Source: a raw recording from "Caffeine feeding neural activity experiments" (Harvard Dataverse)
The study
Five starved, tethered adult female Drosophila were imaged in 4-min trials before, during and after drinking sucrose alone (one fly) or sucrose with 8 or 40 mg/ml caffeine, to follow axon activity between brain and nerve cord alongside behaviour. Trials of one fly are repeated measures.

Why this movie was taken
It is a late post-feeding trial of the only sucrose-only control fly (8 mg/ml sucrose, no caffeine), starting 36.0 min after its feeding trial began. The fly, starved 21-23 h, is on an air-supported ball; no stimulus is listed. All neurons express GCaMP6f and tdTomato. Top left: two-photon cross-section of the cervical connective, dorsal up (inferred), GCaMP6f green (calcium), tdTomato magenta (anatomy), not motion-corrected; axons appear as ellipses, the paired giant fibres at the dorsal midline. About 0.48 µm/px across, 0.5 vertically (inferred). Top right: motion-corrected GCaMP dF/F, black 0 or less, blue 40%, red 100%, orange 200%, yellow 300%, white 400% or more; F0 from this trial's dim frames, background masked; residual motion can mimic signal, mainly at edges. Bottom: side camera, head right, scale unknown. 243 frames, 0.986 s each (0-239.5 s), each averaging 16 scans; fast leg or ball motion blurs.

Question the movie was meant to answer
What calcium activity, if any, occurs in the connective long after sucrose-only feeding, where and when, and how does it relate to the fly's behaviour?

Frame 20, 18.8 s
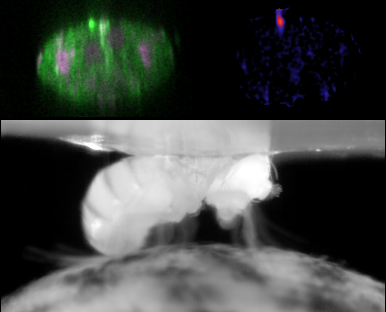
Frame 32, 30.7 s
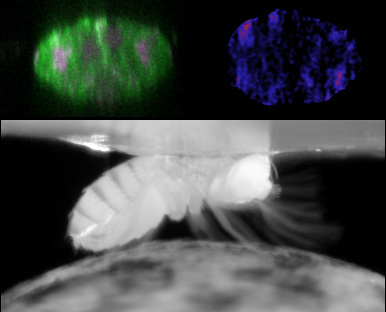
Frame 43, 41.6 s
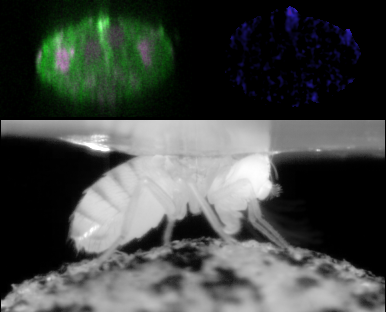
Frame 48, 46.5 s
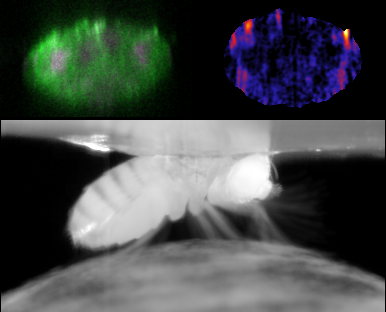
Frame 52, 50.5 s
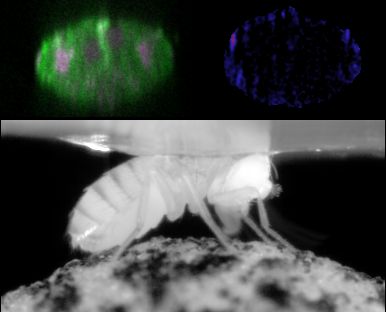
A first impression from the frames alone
The lateral walking axons stay low while the ball still turns in curled bouts, suggesting two locomotor modes with different neck-connective signatures. Seen: at 12.9 s the ball is fully blurred and at 228.6 and 239.5 s it clearly turns, yet the lateral foci that reach 100% or more in ordinary walking are almost absent. Inference: lateral axons report or drive a particular gait, perhaps forward walking, and not leg movement as such. If they were general leg-proprioceptive feedback, they should be active in both modes. This constrains their role more than the walking correlation does.

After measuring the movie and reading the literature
Walking axons fall quiet in rear-leg bouts
In one fly, neck nerve fibres that light up during walking stayed dark in about four short bouts when the abdomen was curled, the proboscis was out and the hind legs stretched back, although the ball still moved; curling the abdomen alone did not darken them.

The deciding test could not be run: ball speed is not recoverable from one-second averages, so nobody can say from this file whether the axons stay silent at matched speed.

When this fly walks, axon groups at both sides of the neck connective light up. The first reader saw that in some curled-abdomen bouts they stay dark although the ball moves, and proposed two locomotor modes.

The dark frames are real: 0.00-0.10 dF/F in six lateral regions against 0.17-0.55 in walking, while a dorsomedial axon stays active. Could averaging, masking or image motion have made this? Probably not: aligned on the red anatomical label, walking green rises 17-35% and the dark state sits near rest, while red changes little except at one edge region.

Curl is not what matters. Of 42 curled frames with a moving ball, 17 of 19 with the proboscis out are dark, against 1 of 23 without it. By bout, all 4 of the first kind are below all 10 of the second. Curled frames without the proboscis out match ordinary walking, 0.272 and 0.271. Curled moving frames also stay bright in the same fly at 15 min and in an unfed fly. I chose the proboscis split after seeing the data; it holds across thresholds. The dark state itself is unreplicated: four bouts, one fly, one movie.

In the 15 frames viewed from these bouts the hind legs stretch back and blur behind the abdomen, and the forelegs reach forward less. I read this as hind-leg rubbing or abdominal grooming, about even odds. Evidence against: hind-leg streaks alone do not predict darkness, since 10 of 27 such moving frames here and 7 of 9 at 15 min are not dark, and ball blur is the strongest predictor overall.

Slow or passive ball motion is the main rival. The few dark frames that could be matched moved 12-32 px per second, and only three frames of this state fall in the strongest blur class, one of them not dark. Frame 14, blurred like fast walking and still dark, argues the other way.

That these axons follow walking and not leg movement as such fits this movie and is known in kind: descending neurons predominantly encode walking rather than posterior movements (PMC9605690), and ascending neurons encode states, not joint angles (PMC10076225). The source passages I read do not report it. What is left is where these mixed axons lie and one fly's posture. Two locomotor modes are not shown.

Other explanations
(a) Slow, weak or passive ball motion, about 28%. For: where consecutive low frames matched above the null maximum (0.68), the ball moved only 12-32 px/s, rearward (frames 15, 20, 217, 232; frame 214, not low, moved +10); only 3 low-state frames are in the strongest blur and one of them is not low; lateral signal follows blur (Spearman 0.59). Against: frame 14 is as blurred as fast walking with 0.06; the middle blur class differs, 0.040 vs 0.305. Not excluded, since speed is unmeasured.

(b) A distinct gait or walking-direction code, as first proposed, about 12%. The low frames that could be matched go rearward under the fly, which would be forward walking and is against 'forward walking turns them on'. Across the movie, rearward steps have lateral 0.07 (n=6) and forward ones 0.13 (n=10): too few to decide.

(c) Image motion, averaging or masking artefact, about 5%. One-second bins and edge ROIs could blend or inflate signal, and the connective shifts more in walking. Against: red changes little while green rises 17-35%.

(d) Proboscis extension itself, or another state that goes with it, about 5%. Uncurled moving PE frames are only partly lower, 0.196 (7 of 22 below 0.10).

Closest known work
PMC9605690 (opened by passages), the nearest: about 60% of descending neurons encode walking, none encode posterior movements best, and a balanced two-behaviour regression shows that they predominantly encode walking rather than posterior movements. Same: walking axons less tied to hind-leg/abdominal movements. Differs: descending neurons only, several flies, walking neurons spread through the dorsal connective; here pan-neuronal, one fly, lateral and ventrolateral sides. Left as new: only the location of these mixed axons and the combined posture.

PMC10076225 (opened by passages): ascending neurons mostly encode states such as forward walking and rest, not joint angles; pushing, hind-leg rubbing, abdominal grooming and PE are separate classes. Same: state, not leg motion as such. Differs: sparse lines.

PMC6197219 (opened by passages): moonwalker ascending neurons go with limb push-down, moonwalker descending neurons with backward walking. Same site and method; different cells.

PMC9411199 (opened by passages): source paper; does not address this.

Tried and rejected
- Curl as the cause: rejected (p=0.51; bright curled frames in two other movies).
- Hind-leg streak alone as the marker: does not hold; 10 of 27 frames here and 7 of 9 at 15 min stay above 0.10.
- Ball direction from consecutive frames: random pairs reach a match of 0.68; too few moving frames exceed it.
- Streak length as speed: 15 px low vs 13 px walking, uninformative.
- Whole-image dimming or focus loss: rejected; medial focus on, tdTomato stable.
- Saturation: 0.06% of values in the raw green panel.

